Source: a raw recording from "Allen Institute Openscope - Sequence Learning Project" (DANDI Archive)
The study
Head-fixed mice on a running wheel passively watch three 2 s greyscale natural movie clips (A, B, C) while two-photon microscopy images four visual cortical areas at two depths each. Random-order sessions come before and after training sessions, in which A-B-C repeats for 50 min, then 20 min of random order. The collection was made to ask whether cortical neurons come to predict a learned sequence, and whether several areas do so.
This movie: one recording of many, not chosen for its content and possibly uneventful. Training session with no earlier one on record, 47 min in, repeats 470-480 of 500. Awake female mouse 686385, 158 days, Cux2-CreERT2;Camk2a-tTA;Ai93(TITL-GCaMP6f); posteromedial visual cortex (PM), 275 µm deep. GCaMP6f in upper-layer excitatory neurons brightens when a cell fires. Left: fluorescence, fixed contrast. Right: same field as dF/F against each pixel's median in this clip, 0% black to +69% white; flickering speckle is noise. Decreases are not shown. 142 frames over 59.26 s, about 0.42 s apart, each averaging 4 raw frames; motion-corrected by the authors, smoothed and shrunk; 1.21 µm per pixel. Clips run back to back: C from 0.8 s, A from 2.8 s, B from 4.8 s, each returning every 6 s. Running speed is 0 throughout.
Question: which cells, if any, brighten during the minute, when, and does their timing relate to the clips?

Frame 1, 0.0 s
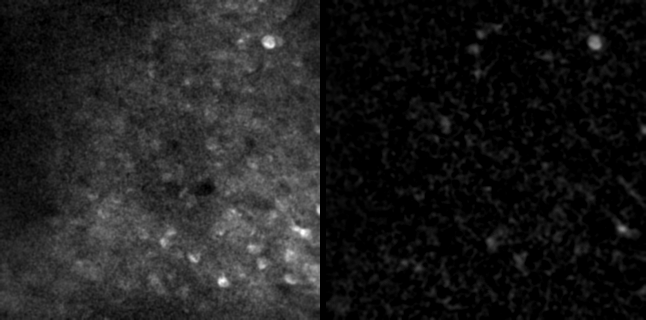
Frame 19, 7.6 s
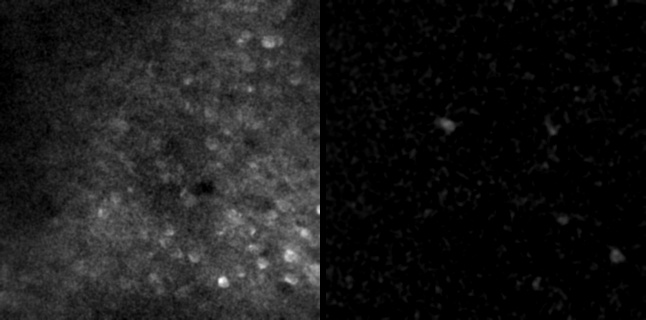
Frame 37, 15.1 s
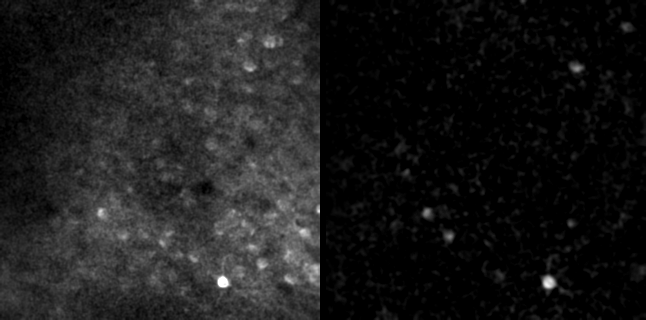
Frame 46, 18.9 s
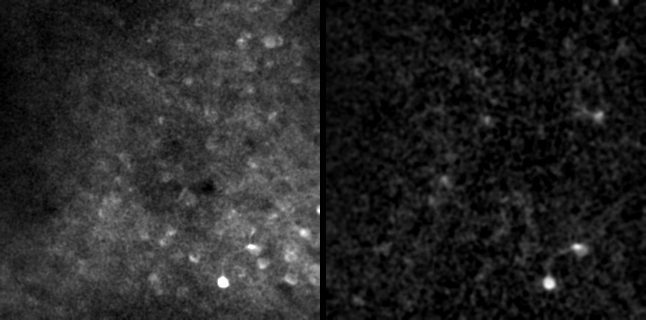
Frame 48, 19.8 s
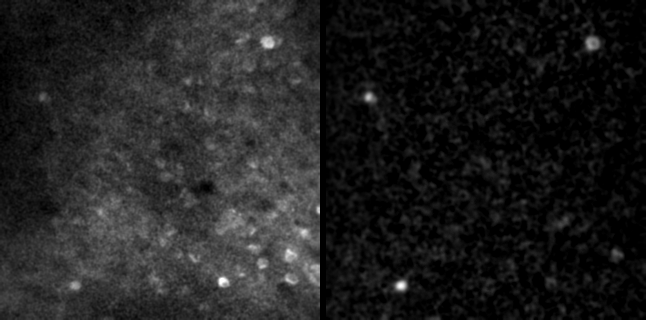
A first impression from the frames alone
The general background signal seems to rise from mid-B into early C and sink from late C through A. Seen: the weak dF/F speckle between cells rises and falls together across the field. In the sampled frames it is strong mostly from mid-B to early C (0.0, 18.9, 24.0, 29.4, 30.3, 30.7, 37.0, 37.8, 41.6, 48.3 s). It is weakest mostly in late C, A or around the A-B handover (3.4, 5.0, 8.4, 21.9, 28.6, 33.2, 38.7, 40.3, 52.1, 56.3, 59.3 s). Exceptions include 10.1 s (A, raised), 1.7 s (mid-C, low) and 53.8 s (mid-B, low). The notes called single lifts neuropil but did not test their phase. Established: more pixels clear a median threshold when the field mean rises, so speckle density is a crude meter of that mean. Inference: a clip-locked neuropil or population drive could sit beneath the sparse somatic firing. Monitor light leaking into the detector is a serious alternative, because it would also follow the clips. Slow arousal or focus changes could contribute.

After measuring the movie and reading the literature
Background brain glow follows the film clips
The faint glow between nerve cells in a mouse's visual cortex rises and falls by one to two percent in step with three repeated film clips, probably because the tissue responds to the film, although this one minute alone cannot rule out some screen light reaching the detector.

The test that would settle the cause, comparison with clip luminance and pupil, cannot be run, and the leak test inside this movie is undecided. The observation itself is real.

With display scaling undone, the tissue between transient-bearing cells brightens and dims together across the field (SD 2.0%; 63 patches, mean r 0.72). Folded on the 6 s sequence it is lowest as B begins (-1.6%), peaks a second into B (+1.75%) and decays through C to a shallow plateau in A. Nine complete repeats agree more than rolled ones (r 0.154, p 0.018); the reader's own contrast is +1.4% and positive in 8 of 9 cycles. Twenty of 21 listed high or low frames are on the right side. Folding takes 23% of variance, so most fluctuation is not clip-locked. Averaging, smoothing and excerpting would not create the lock.

Locking recurs in 4 of 5 other movies: 3 of 3 fixed-order, 1 of 2 random-order. The described phase recurs only in the same mouse and plane nine days later (fold r 0.78); in two V1 movies the profile differs and the reader's contrast is near zero. In random order the day before training, B rises in 9 of 11 presentations and A falls in 6 of 6, so training is not needed. The AM movie shows no match.

Is it screen light? In this movie the vessel rises 20.5±5.8 units and surrounding tissue 40.4±9.3, but tissue exceeds vessel in only 5 of 9 cycles, and scaling with fluorescence is 5 of 9. The same vessel is more decisive elsewhere: 8 of 9 cycles at 167 d (difference 26.0±7.9), and B minus grey in random order (difference 29.8±9.1). After every additive, proportional and global-gain component is removed, patches keep a repeatable clip-locked pattern in 4 of 4 fixed-order movies (p 0.001). That demonstrates local clip-locked tissue signal, but not that the field-wide part is wholly neural. Against the neural reading, one V1 movie has a positive additive term (41.5±18.0) and no clear scaling, and the vessel's own rise could contain some leak. Lateral motion is under a quarter pixel in main and unrelated; axial motion is untested.

The likeliest reading (about 75%) is a content-driven population signal in processes and out-of-focus cells, shared with pixels holding active somata. Neuropil, somatic spill and arousal are not separated.

The record does not mention it and no source paper was found. Visually driven, coherent, reliable neuropil is known in V1 (PMC5519560); reliable widefield responses to natural movies are known across areas (PMC7366664). What is left is a PM example in one mouse, useful as a caution to subtract background before calling cells clip-locked.

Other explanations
1. Monitor light leak as main cause (about 12%). For: follows the clips; grey being lowest could also be luminance; vessel and corner rise; in main and two V1 movies fluorescence scaling is not significant per cycle (positive in 5/9, 5/9, 7/10). Against: unequal vessel and tissue rises in two of three same-mouse movies, 8 of 9 cycles positive scaling at 167 d, and different fold shapes in PM and V1 under the same clip labels (rig or screen could differ). A minor leak added to a neural signal is not excluded. Control: 30 units injected additively gave median bright/dim ratio 0.89 (IQR 0.40-1.56), multiplicatively 1.85 (1.23-2.51); the ratio test is weak in one minute.
2. Motion, focus or laser gain (about 4%). In-plane shift at most 0.22 px in main, r 0.02 with the signal; speed 0. Sharpness correlates 0.16 in main but 0.52, -0.48, 0.13 and 0.52 in other movies; axial motion untested.
3. Spill from somata: a contributor, not separated from neuropil; still neural.
4. Arousal: may explain the unlocked remainder, or clip-evoked arousal some of the locking (about 4% as main cause); untested, no pupil trace.
5. Learned prediction as main cause (about 3%): content response already present before training.
6. Chance period match in main (about 2%): p 0.018 alone, but same-mouse replicate fold r 0.78.

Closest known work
Nearest: PMC5519560 (opened at passages), visually driven neuropil in mouse V1. Same: two-photon neuropil is visually driven, spatially coherent to at least 200 µm and reliable. Differs: gratings of 0.5-0.6 s with grey gaps, V1, OGB/GCaMP6s. Left as new: only a PM example with back-to-back natural clips, in one mouse.

PMC7366664 (opened at passages). Same: widefield calcium responses reliable over 20 repeats of natural movies across visual areas including PM. Differs: widefield; neuropil in its two-photon data is subtracted as contamination.

PMC8397750 (opened at passages). V1 cells respond in stable episodes to a repeated natural movie; neuropil traces in a supplementary figure by caption mention, used for correction. Differs: cell-centred, V1.

PMC10849505 (opened at passages). Multi-day visual sequence learning in V1 L2/3, neuropil subtracted. Differs: not background, not PM.

PMC10619982 (abstract only). Movie-segment tuning of units.

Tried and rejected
Phase-randomised surrogates (p 0.42; also 0.39, 0.11, 0.55 in the other fixed-order movies) were dropped: the clip holds nearly ten whole periods, so they keep power at 6 s and its harmonics and cannot test locking; per-repeat shifts replaced them. The first mask failed in the AM movie and was redone. An automatic vessel mask was nearly as bright as neuropil (1315 vs 1350) and gave way to a hand-placed vessel. Zero-fluorescence extrapolation was not used, since detector offset is unknown. Windows in a check were tuned to V1 folds after seeing them; fixed windows in a check weakened the scaling result and are the ones relied on. The first patch-residual test could be mimicked by leak plus neuropil with different maps; the stricter version replaced it. A V1-before-PM lag was not claimed.

